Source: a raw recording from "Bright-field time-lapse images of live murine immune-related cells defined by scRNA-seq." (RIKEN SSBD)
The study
Single live mouse cells were filmed in bright field, then isolated by an automated cell picker and profiled by single-cell RNA sequencing, which gave each cell its type. One set covers three cell lines (T cell, leukemia, hematopoietic progenitor); another covers primary CD4+ T, CD8+ T and B cells from blood.

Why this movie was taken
It is one of many single-cell recordings, made to pair the label-free appearance of live cells with a sequencing-based type. This cell was assigned to the T cell line; the three lines were apparently imaged as a mixture (inferred from the file name). No treatment, stimulus or control is recorded; medium, temperature and substrate are unknown. Nikon Ti2-E, 20x objective, one focal plane, greyscale transmitted light; brightness is optical contrast and depends on focus, not a reporter. 30 frames, 1 min apart, 0 to 29 min. The field is a 32 x 32 µm crop, enlarged 4x (0.08 µm per pixel as shown), so fine detail is interpolated. Contrast is fixed; no frames were dropped or averaged. The crop appears re-centred on the cell in each frame, so travel across the dish cannot be read.

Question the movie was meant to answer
What do the outline, size and internal texture of a live cell of this type look like in bright field, and do they change over about half an hour?

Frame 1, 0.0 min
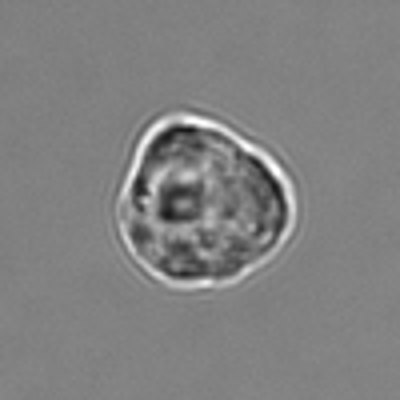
This is a single mouse T-lineage cell from a proliferating line, and it is intact and only mildly polarised. It spans about 14 µm, well above the 6-7 µm typical of resting blood T cells and in keeping with a growing lymphoblast. In such cells a large nucleus fills most of the volume, leaving a thin cytoplasm with mitochondria and vesicles. Beneath the membrane, an actomyosin cortex sets the shape: uniform tension rounds the cell, while local actin assembly or cortical weakening pushes out lobes, ruffles or blebs.

Here the outline is a blunt, rounded triangle with flattened sides and a shallow dip between two lobes, so cortical tension is probably uneven, although weak adhesion could also contribute. The continuous, sharp boundary and mottled interior argue against lysis or advanced apoptosis, and no cleavage furrow is present. The dark ringed body off-centre could be a nucleolus, or a vacuole or vesicle cluster; unlabelled contrast in one focal plane cannot decide, and the nuclear edge is not clearly resolved.

With no stimulus recorded, the movie probes baseline behaviour: whether outline, size and organelle arrangement persist or remodel over half an hour, in a cell whose transcriptome is then read. Migration cannot be judged because the crop follows the cell.

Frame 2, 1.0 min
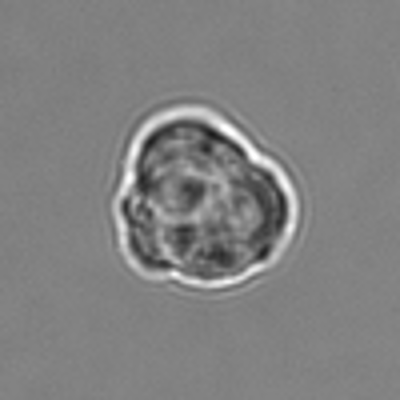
The cell is actively remodelling its cortex: within one minute the blunt triangle has become a lobed outline. The shallow dip between the upper and side lobes has sharpened into a notch, the upper lobe has bulged outward by roughly half a micrometre, and a new lobe has appeared at the lower left, set off by an indentation on each side. Overall span is nearly unchanged, so the cell is probably redistributing its contents rather than swelling. Local actomyosin contraction at the notches, with cytoplasm pushed into weaker cortex between them, would act this fast; actin-driven protrusion is an alternative. The lobes contain mottled cytoplasm rather than looking clear, unlike fresh blebs. Several separate notches also argue against a single cleavage furrow.

Inside, the compact dark ring has given way to a paler rounded area with an off-centre dark spot. Organelle movement, cell rotation or a focus shift could each cause that, so its identity stays open.

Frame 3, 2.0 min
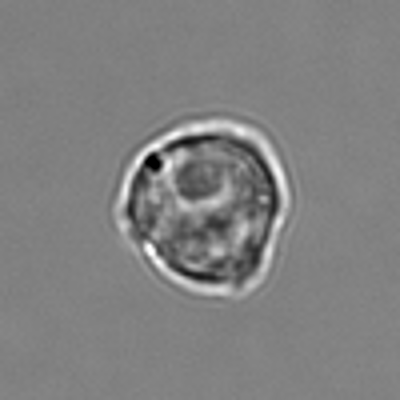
The cell has largely undone its lobes within a minute: the notch beside the upper lobe is gone and the lower-left lobe has flattened, leaving a rounder body with a blunt corner at the lower right and a small step on the lower-left flank. Cortical tension has probably evened out as local contractions relaxed and actomyosin drew the bulges back in. Such quick reversal suggests transient cortical fluctuation rather than stable polarity or a committed furrow. The span is still about 14 µm, so there is no sign of marked swelling or shrinkage.

Inside, an oval body of roughly 3-4 µm is now distinct, bordered below by a pale crescent; a large nucleolus or a vacuole could look like this. A very dark, compact granule just over 1 µm across now stands out against the upper-left cortex. It need not be new: at 0 min a small bright spot with a dark border lay 3-4 µm lower on the same flank, and the same refractile body could have been carried up and through focus. Its strong contrast suggests a lipid droplet or dense vesicle, though a surface particle is possible. Because so much texture changed together, the cell may have rolled, or focus shifted, so new organelle formation cannot be inferred.

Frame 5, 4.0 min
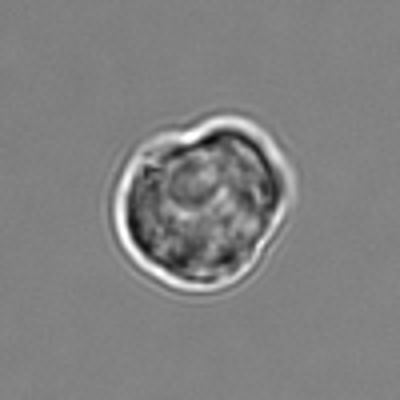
The cell keeps reshaping its cortex, and a new deformation has formed where the outline was smooth. The lower corner and lower-left step were drawn in, the upper-left edge briefly flattened beside the dark granule, and then within the last minute a shallow lobe swelled there, leaving a notch against the upper shoulder. The lobe's smooth, pale rim lies outside a dark line that continues inward from the notch. That would fit a small bleb, with membrane lifted off the cortex and filled by organelle-poor fluid, although a thin actin-driven ruffle or overlapping fold could look the same. The span stays near 14 µm, so contents are probably shifting rather than the cell swelling.

The oval body and its pale crescent persist in nearly the same place, so this is a lasting structure, and wholesale rolling is less likely over these two minutes. The granule has given way to a small, fainter wedge; it probably moved out of focus, since loss of contrast alone does not show dissolution or release.

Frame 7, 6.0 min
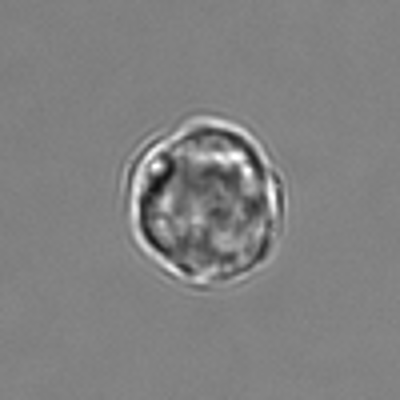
The cell is still shifting where its cortex pulls in and where it gives way. By 5 min the notch beside the upper shoulder had largely filled and a sharp pinch had formed on the opposite flank. By 6 min a thin double contour borders that flank, probably a ruffle, membrane fold or shallow bleb seen edge-on. The cell has narrowed from about 14 to 12.5 µm across while its height has changed little. Contraction with contents displaced along the viewing axis could explain this without volume loss, but the outer rim also weakened, so a focus shift probably contributes.

A refractile granule is again visible at the upper-left cortex in both of these minutes, now with a bright centre beside a dark crescent. If it is the body seen at 2 min, this contrast reversal supports movement through focus rather than dissolution. The oval body's pale border shifted at 5 min, and the body is no longer distinct at 6 min, so it was less stably placed than I suggested; partial rolling is again plausible.

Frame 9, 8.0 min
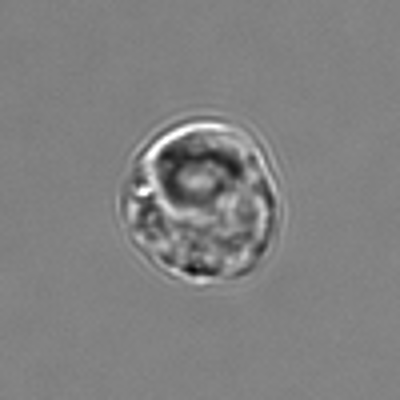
The cell has separated optically into a smooth upper domain and a granular lower half, mostly within the last minute. The thin contour on the opposite flank was gone by 7 min, a blunt upper corner rose and was drawn in, and the outline rounded. The cell measures 12-13 µm across, but its rim has also faded to one of its faintest states so far, so the narrowing may be partly a change of focal depth rather than of size.

The upper domain, about 7 µm wide, contains a dark ring with a pale centre. Its pale border runs on from the outer rim into the cell, so it is probably a cortical lobe tilted toward or away from the viewer and overlapping the body. A nucleus pushed to one side is an alternative, with the ring a nucleolus or an optical effect. The oval with a pale crescent at 2-4 min may have been a similar fold.

The refractile granule barely moved until 7 min, then shifted about 2.5 µm down its flank and outward to the margin as the upper domain formed. That coincidence favours bulk movement, by partial rolling or cortical flow, over slow organelle transport.

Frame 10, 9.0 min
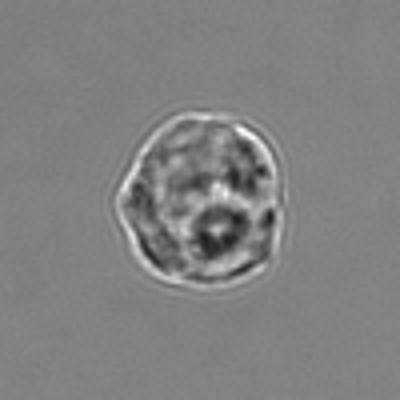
The cell has lost its smooth upper domain within a minute and become mottled almost throughout, with a smaller dark ring, about 4.5 µm across, now in its lower half. A cortical lobe that folded over the body and was then drawn in, or tilted out of view, fits this speed. A nucleus parked at the upper side now looks less likely, unless the whole cell rolled. The new ring lies about 4-5 µm from the old one, so it could be the same structure carried by rolling, or a different lobe or vacuole; one-minute sampling cannot tell.

The cortex is also remodelling at the edge: the flank that held the refractile granule now rises to a blunt point, while the opposite flank has straightened. Local actin protrusion, or tension on either side of the point, could produce this. The granule is no longer recognisable there, probably through rolling or defocus. The cell's projection has grown by about 1 µm, to 13-14 µm, too much too fast to read as growth; spreading of an overlapping lobe or a focus shift is likelier. The boundary is continuous, with no sign of lysis.

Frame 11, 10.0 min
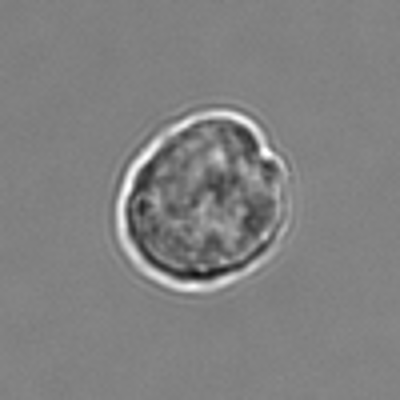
The cell has rounded up along most of its edge while pinching in at one place. The blunt point on the granule flank and the straight opposite flank are gone, so that protrusion was short-lived, probably drawn in as cortical tension evened out. A sharp notch has formed on the upper part of the opposite flank, and below it the margin bows out with a thin double contour about 1 µm wide. This could be a ruffle, a fold or a shallow bleb beside a local actomyosin contraction. The notch is one-sided, so it does not suggest a cleavage furrow.

The dark ring has vanished and the interior is finely mottled throughout. A tilted lobe being drawn in fits, but the rim also became thicker and stronger around most of the cell, so a focal shift probably contributes, and the loss does not show that a vacuole or nucleolus dissolved. The span stays near 14 µm, with no clear swelling and a continuous boundary.

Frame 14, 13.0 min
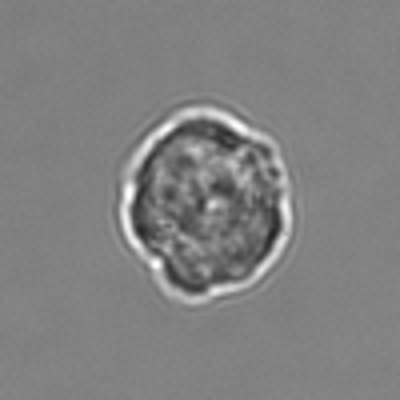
The cell is moving its deformation from one flank to another, with no settled front or rear. By 11 min the notched flank had pushed out a lobe about 2 µm deep, and the margin below it pulled inward. By 12 min that lobe was partly drawn in, and by 13 min it was a low shoulder full of granular cytoplasm. An actin-supported lobe would look like this, but so would an ageing bleb: in other cells blebs expand for 10-30 s, rebuild a cortex inside and are drawn back over 1-2 min (PMC4632591), which one frame a minute cannot follow. The lower end lengthened by about 1 µm by 12 min, while the width stayed similar to that before the lobe. Then, within the last minute, a notch pinched in on the lower opposite flank and set off a lobe at that end. Local actomyosin contraction displacing cytoplasm probably drives this.

A small granule cluster near the left flank appears in every frame, alternately dark, bright and ringed, and shifts about 2 µm inward. If it is one structure, wholesale rolling is unlikely here and the notches reflect real cortical change. The paired ovals at 12 min were gone a minute later, so they are not evidence of two nuclei.

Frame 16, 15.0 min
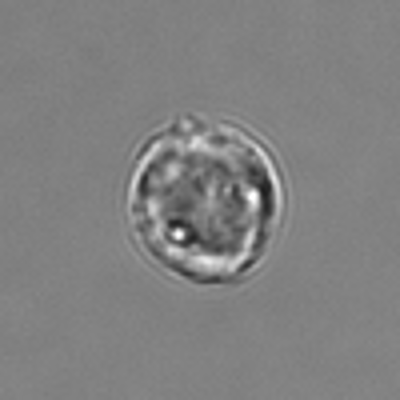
The cell has rounded up, drawing its lobes back over two minutes. By 14 min the lower lobe had flattened and its notch had become a small step; by 15 min that step and the low shoulder were gone, leaving a nearly circular outline. Cortical tension probably evened out again, as after earlier lobes. The cell's projected size fell from about 13.5 by 16 µm to 12.5 by 13.5 µm, but its rim also thinned, so thickening along the viewing axis and a focus shift may explain this without volume loss. A knob 1-2 µm wide remains at the upper edge, perhaps a small bleb or the remnant of a retracted protrusion.

Inside, a finely mottled region about 8 µm across now has a pale border, widest below. It could be the nucleus surrounded by cytoplasm, although an overlapping fold could look similar. The granule beside it is now bright and dark-ringed, near where the granule cluster lay, so it is probably the same refractile body coming into focus, with little rolling.

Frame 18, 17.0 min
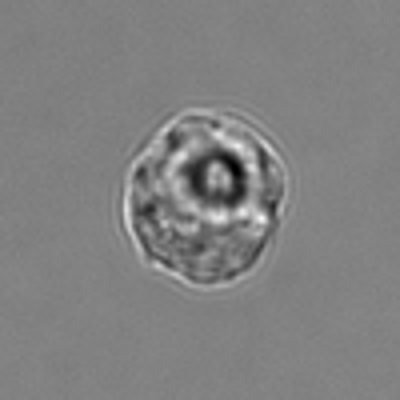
The cell is bulging and retracting at new sites while its interior draws into concentric zones. By 16 min the knob at the upper edge was gone and a granular one about 2 µm wide had formed at the lower margin; that too was gone by 17 min. Bright granules persisted near the earlier refractile body at 16 min, so a new protrusion fits better than one knob carried round by rolling. The outline is now polygonal, with flattened sides and a nick on one flank, probably from uneven cortical tension. It spans about 13 by 14.5 µm, reversing the smaller projection at 15 min.

Inside, a broken dark ring at 16 min became a compact one about 5 µm across with a pale centre and a round pale halo. Such evenly spaced dark and pale circles are what a refractile body or curved lobe gives when it lies above or below the focal plane, and the earlier granule is no longer distinct. An out-of-focus object, or a lobe seen end-on, is therefore likelier than a vacuole or nucleus with a real 5 µm edge. If it is the 8 µm mottled region narrowed, my suggestion that the pale border marked the nuclear edge weakens, because a nucleus is unlikely to shrink that fast.

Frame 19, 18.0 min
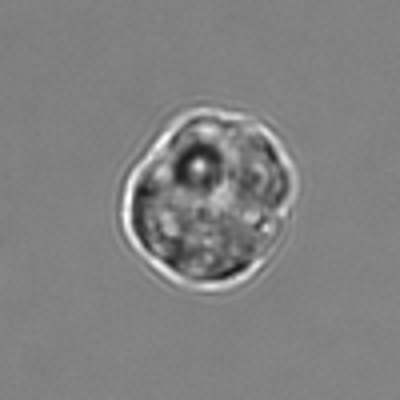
The cell is deepening an existing constriction and pushing out cortex beside it. The nick on the right flank is now a clear notch, and the shoulder above it has bulged outward by nearly 1 µm, widening the cell to about 14 µm while its length barely changes. Local actomyosin contraction displacing cytoplasm into the neighbouring cortex probably explains this. The lobe holds mottled material, which argues against a fresh, clear bleb. Below the notch the margin is faint and thin, perhaps a ruffle or fold, but still closed; without an opposing notch, this does not look like a cleavage furrow.

The dark ring has tightened only slightly, from about 5 to 4-4.5 µm across, shifted about 2 µm toward the upper left, and gained a bright, point-like centre. A bright point inside a dark ring and pale halo is the pattern expected of a refractile body or domed lobe away from the focal plane, and the thicker rim shows that focus changed too. The ring therefore need not be a membrane-bound structure, and its tightening does not show shrinkage. Bright granules remain near the notch, but they may not be those seen earlier on the other side, so rolling cannot be excluded.

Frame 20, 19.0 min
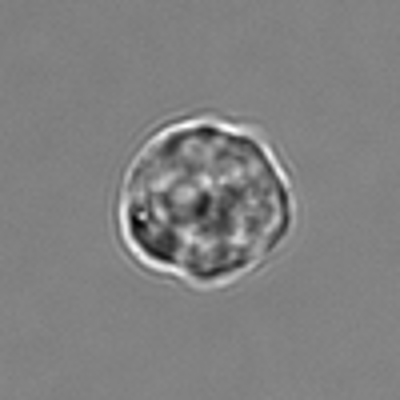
The cell has relaxed the one-sided constriction and drawn its shoulder back within a minute, so that notch was another transient cortical contraction and not the start of a cleavage furrow. The right flank now meets at a blunt corner, while a shallow dent has formed on the lower-left margin, so uneven tension has probably shifted to another site. The cell has shortened by a little under 1 µm, to about 14 µm, at a similar width; thickening along the viewing axis could explain this without volume loss. A faint blister outside the upper-right rim may be a small bleb or ruffle.

Inside, the dark ring has given way to a pale oval with a dark wedge, about 2-3 µm lower. The vacuole, fold or out-of-focus body may have moved, tilted or entered focus; its disappearance does not show dissolution. The bright granules beside the former notch are no longer distinct, and one with a dark crescent now lies against the opposite cortex. It could be a different granule coming into focus, but partial rolling is plausible again.

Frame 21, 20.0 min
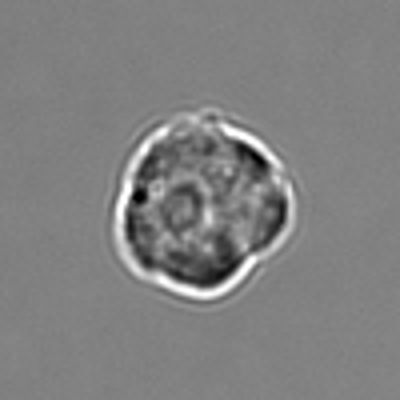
The cell has returned to a multi-lobed shape within a minute, as contraction probably pinches several cortical sites and displaces cytoplasm between them. A sharp notch has formed on the lower-right flank, with a smaller break in the rim above it, while the lower-left dent persists farther along the margin. The lower lobe between dent and notch has bulged, and the cell has lengthened by about 1 µm, from about 14 to 15 µm. Both indentations are shallow and the lobe's base is broad, so this resembles earlier fluctuations more than a cleavage furrow. At the upper edge, a thin-rimmed stretch bears a new knob about 1.5 µm wide, perhaps a small bleb or ruffle.

A dark oval ring, about 3-4 µm across, has reappeared near the previous pale oval. The granule on the neighbouring cortex is now compact and black, about 2 µm farther up. If these are the same structures, wholesale rolling was limited; focus or tilt probably changed their contrast, so the ring need not be newly formed.

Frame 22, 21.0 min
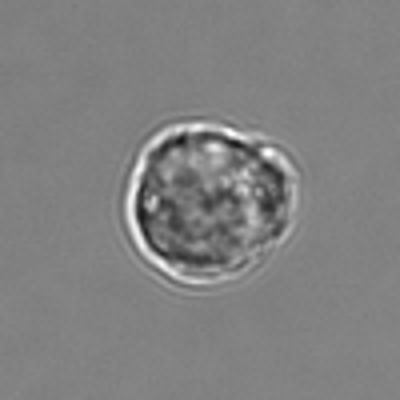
The cell has pulled most of its lobes back in and rounded up within a minute, probably as actomyosin tension evened out along the cortex. The lower lobe, the lower-left dent and the upper knob are gone, and the cell has shortened from about 15 to 13 µm while narrowing only slightly. It could have thickened along the viewing axis without losing volume, although the thinner rim suggests that focus also shifted.

The right flank still bulges. Its upper border is now a distinct step, and the sharp notch below has softened into a faint stretch of margin, so this lobe has outlasted the others. It holds granular cytoplasm, more like a displaced cell lobe than a fresh, clear bleb. Along the lower edge, a pale crescent up to 1 µm wide lies outside a dark inner line, perhaps a shallow bleb, thin ruffle or overlapping fold.

The ring has disappeared again. A bright granule lies near where the black one sat; if they are the same, contrast reversal through focus fits better than wholesale rolling.

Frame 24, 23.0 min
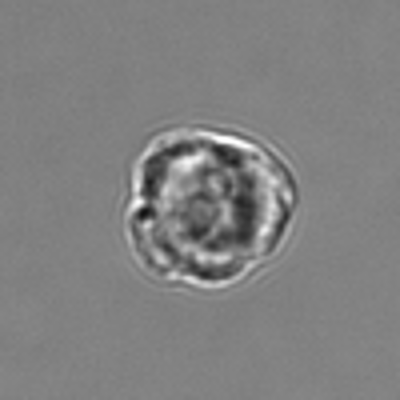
The cell is smoothing its persistent right-flank lobe while pinching in on the opposite side. By 22 min the lobe's upper step had blended into a tapered corner and the pale crescent along the lower edge was less distinct. That blunt corner is still present at 23 min, so the bulge has outlasted the others by several minutes, but it has not extended further or become an advancing front. Within the last minute, neighbouring notches formed on the left and lower-left flanks, setting off a broad lobe between them. The span stays near 13 µm, so local actomyosin contraction is probably shifting cytoplasm within the cell, with no sign of swelling or of a paired cleavage furrow.

A compact black granule now sits at the left notch, within about 1 µm of the bright one at 21 min. If it is the same refractile body, wholesale rolling was limited and this notch is real cortical remodelling.

Inside, the mottling has given way to dark and pale zones around a faint ring about 3 µm wide. Overlapping folds, a vacuole or nuclear structure could produce this; focus probably contributes, so chromatin condensation cannot be inferred.

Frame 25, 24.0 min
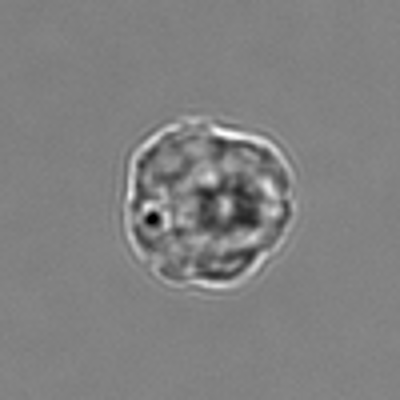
The cell has released the pinch on its left flank within a minute, making that notch another brief cortical contraction. The left margin is smooth again and the upper-left shoulder has filled out, while the lower-left indentation survives as shallow breaks around a small lobe. The opposite corner has also rounded, so tension has probably evened out over much of the cortex. At the upper edge, however, a low, thin-rimmed bulge about 2.5 µm wide has formed, perhaps a small bleb or ruffle where the cortex is weaker. The cell is nearly 1 µm taller at a similar width, a change small enough for cytoplasm to have shifted without swelling.

The black granule is now round and bright-ringed, and lies 1-2 µm inside the margin. An internal lipid droplet or dense vesicle therefore fits better than a particle stuck to the side, although one above or below the cell remains possible. Its small displacement again argues against wholesale rolling.

The faint inner ring has given way to a dark patch with a pale centre; focus or overlapping folds could explain this without nuclear change.

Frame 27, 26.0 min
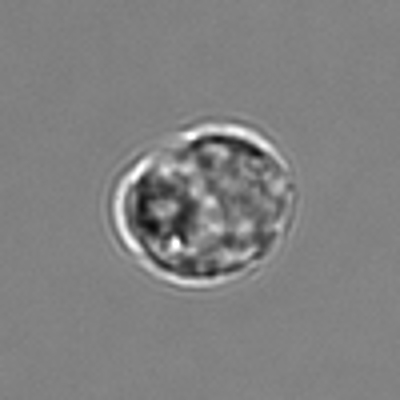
The cell passes through another cycle of uneven and then relaxed cortical tension, ending with one side pinched in. By 25 min the thin-rimmed upper bulge and lower-left breaks had been absorbed and the outline had become a blunt polygon with flattened sides. A minute later its corners were gone, and a shallow notch on the upper-left margin set off a rounded left lobe. The cell is now an oval of about 14 by 13 µm, so contents probably shifted without swelling. The opposite margin stays smooth, which argues against a cleavage furrow.

The dark patch with a pale centre, haloed near mid-cell at 25 min, now sits inside the left lobe, some 3-4 µm away. If it is one structure, organelles moved or the cell partly rolled; equally, each curved lobe may act as a lens, so the pattern need not mark a nucleus or vacuole. The black granule was lost at 25 min; a bright one now lies nearly 3 µm from its old site, farther inside the cell, possibly the same body at another focal depth. A thicker rim also suggests a focus shift.

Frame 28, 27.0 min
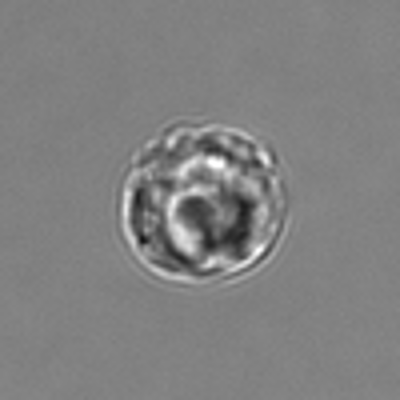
The cell has released the upper-left pinch and drawn its left lobe back into a nearly circular body within a minute, as cortical tension probably evened out again. It narrowed from about 14 to 13 µm with little change in height, so slight thickening along the viewing axis could explain this without volume loss. Where the notch lay, the margin is now granular and finely scalloped, with a low knob about 2 µm wide. Small ruffles fit this cytoplasm-filled edge better than clear blebs, though membrane slack left by the retracted lobe is possible.

The dark patch vanished along with the left lobe, which fits my suggestion that a curved lobe acts as a lens. A pale arc now encloses dark zones about 6-7 µm across in the lower half, perhaps a lobe overlapping the body, a vacuole or part of the nucleus. The bright granule is gone; a black spot about 2.5 µm away, near the left cortex, may be the same body. The thinner rim indicates a focus shift, so nuclear change cannot be inferred.

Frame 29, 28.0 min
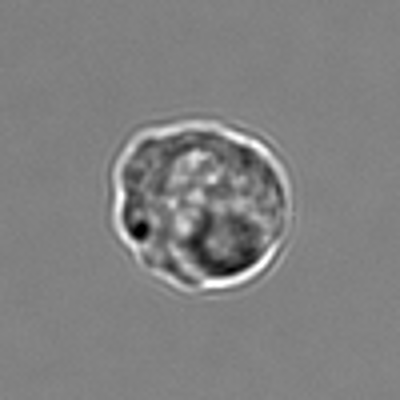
The cell has left its rounded state within a minute and is bulging and pinching again, mainly along its left side. The upper-left shoulder, flattened and scalloped at 27 min, has filled out smoothly, while a shallow dent below it and a step on the lower-left flank mark where the cortex is probably contracting and displacing cytoplasm. The ruffles and upper knob were therefore short-lived. The cell's projection has grown in both directions, by roughly 1 µm each, to about 14 µm. Flattening along the viewing axis could contribute, but the rim also thickened, so much of this probably reflects focal depth and it is not evidence of swelling.

The dark zones with a pale centre persist in the lower-right part. The bright outer rim there continues into the cell as a pale ridge, so a cortical lobe overlapping the body now fits better than a nucleus or vacuole. The black granule lies within about 1 µm of its 27 min position, supporting one lasting refractile body and limited rolling. It looks larger, but the same focus shift could cause that, so growth cannot be inferred.

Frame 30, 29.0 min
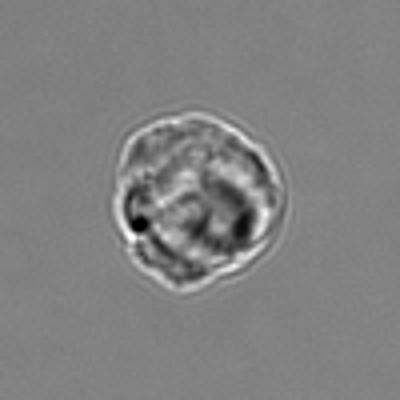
The cell has shifted its cortical deformation from the left side to the lower margin, so the recording ends in ongoing remodelling, not a settled shape. The left dent has smoothed out, while the lower-right margin has drawn in and straightened, leaving a blunt lower corner. Local actomyosin contraction probably pulled this margin in and displaced cytoplasm. The cell narrowed from about 14 to 13 µm and lengthened slightly, without sign of swelling or lysis.

A small nick persists just below the black granule, and a dark line now runs inward from it, probably a fold setting off the lower lobe. The granule itself moved only about 0.5 µm, so wholesale rolling is unlikely. The dark zones with a pale centre persist but sit 1-2 µm higher, with a pale crescent now inside a thin outer contour on the right. An overlapping lobe still fits, but the earlier ridge is gone, so a vacuole or nuclear structure remains possible.

Over 29 minutes the cell showed repeated, reversible lobes and pinches, but no stable front or division.

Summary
This T-lineage cell behaves as a contractile bag of cytoplasm: its actomyosin cortex probably pinches in at some sites while other sites bulge, then tension evens out. Lobes arose within one minute of the start, relaxed by 2 min, and recurred. A smooth, ring-containing domain appeared at 8 min and was gone at 9 min. A 2 µm lobe formed at 11 min and sank back, and the cell was nearly circular at 15 min. Notching resumed at 17-18 min, relaxed at 19 min, became multi-lobed at 20 min and largely resolved at 21 min. The right-flank bulge lasted longest, as a tapered corner until 23 min. Neighbouring notches formed on the left side at 23 min, a near-circular state returned at 27 min, and deformation continued at 29 min. Span stayed about 12-16 µm, with a closed boundary and no lasting front, lysis or division. Myosin and actin were not labelled, so this mechanism is inferred.

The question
The movie answers partly. The cell's projected size is about the same at the start and end (equivalent diameter near 14 µm at 0 and 29 min). It looked smallest at 6-8 and 15-16 min, but apparent area rises and falls with the strength of the outer rim, so much of that is probably focus, and volume cannot be measured in one plane. The outline cycles between rounded (8, 15, 27 min), polygonal (17 min) and lobed (1, 20, 23 min) on a scale of a minute or so. The interior stays granular, while dark rings, pale borders and zones change repeatedly (0, 8, 17, 29 min); organelle change is not established, nor is the nucleus resolved. Among three other cells of this line in the dataset, one deformed about as much and two stayed rounder and changed about half as much per minute. One progenitor-line cell was also lobed, while one leukemia-line cell was often elongated with narrow protrusions. Lobing is therefore neither universal in the T cell line nor unique to it, and so few cells cannot define a type.

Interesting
1. Lobes reverse quickly and move between sites. In other cells blebs expand in 10-30 s and retract over 1-2 min (PMC4632591), so one frame a minute cannot separate blebs from actin-driven lobes. The cause could be baseline cortical excitability, weak adhesion or imaging stress. I am confident of the reversals, not their cause. Film actin and myosin reporters every few seconds, inhibit myosin II or Arp2/3, and vary light dose and substrate.

2. A refractile spot stays on the left side but is not fixed: it lies upper left at 2-7 min, at mid-left at 8 min, lower left at 14-15 min, and left to lower left at 20-29 min. If it is one lipid droplet or dense vesicle, it swept about 90 degrees, some 6 µm, around the cell between 2 and 15 min, suggesting partial rolling, cortical flow or transport. Identity is uncertain, since it was lost in several frames. Use a lipid dye, a lysosome dye and z-stacks.

3. Dark rings with pale centres recur at different sizes and positions. At 17-18 min the concentric dark and pale circles look like a refractile body or curved lobe out of focus; a vacuole or nuclear structure remains possible. I lean toward an optical origin. Combine membrane and DNA dyes with three-dimensional imaging.

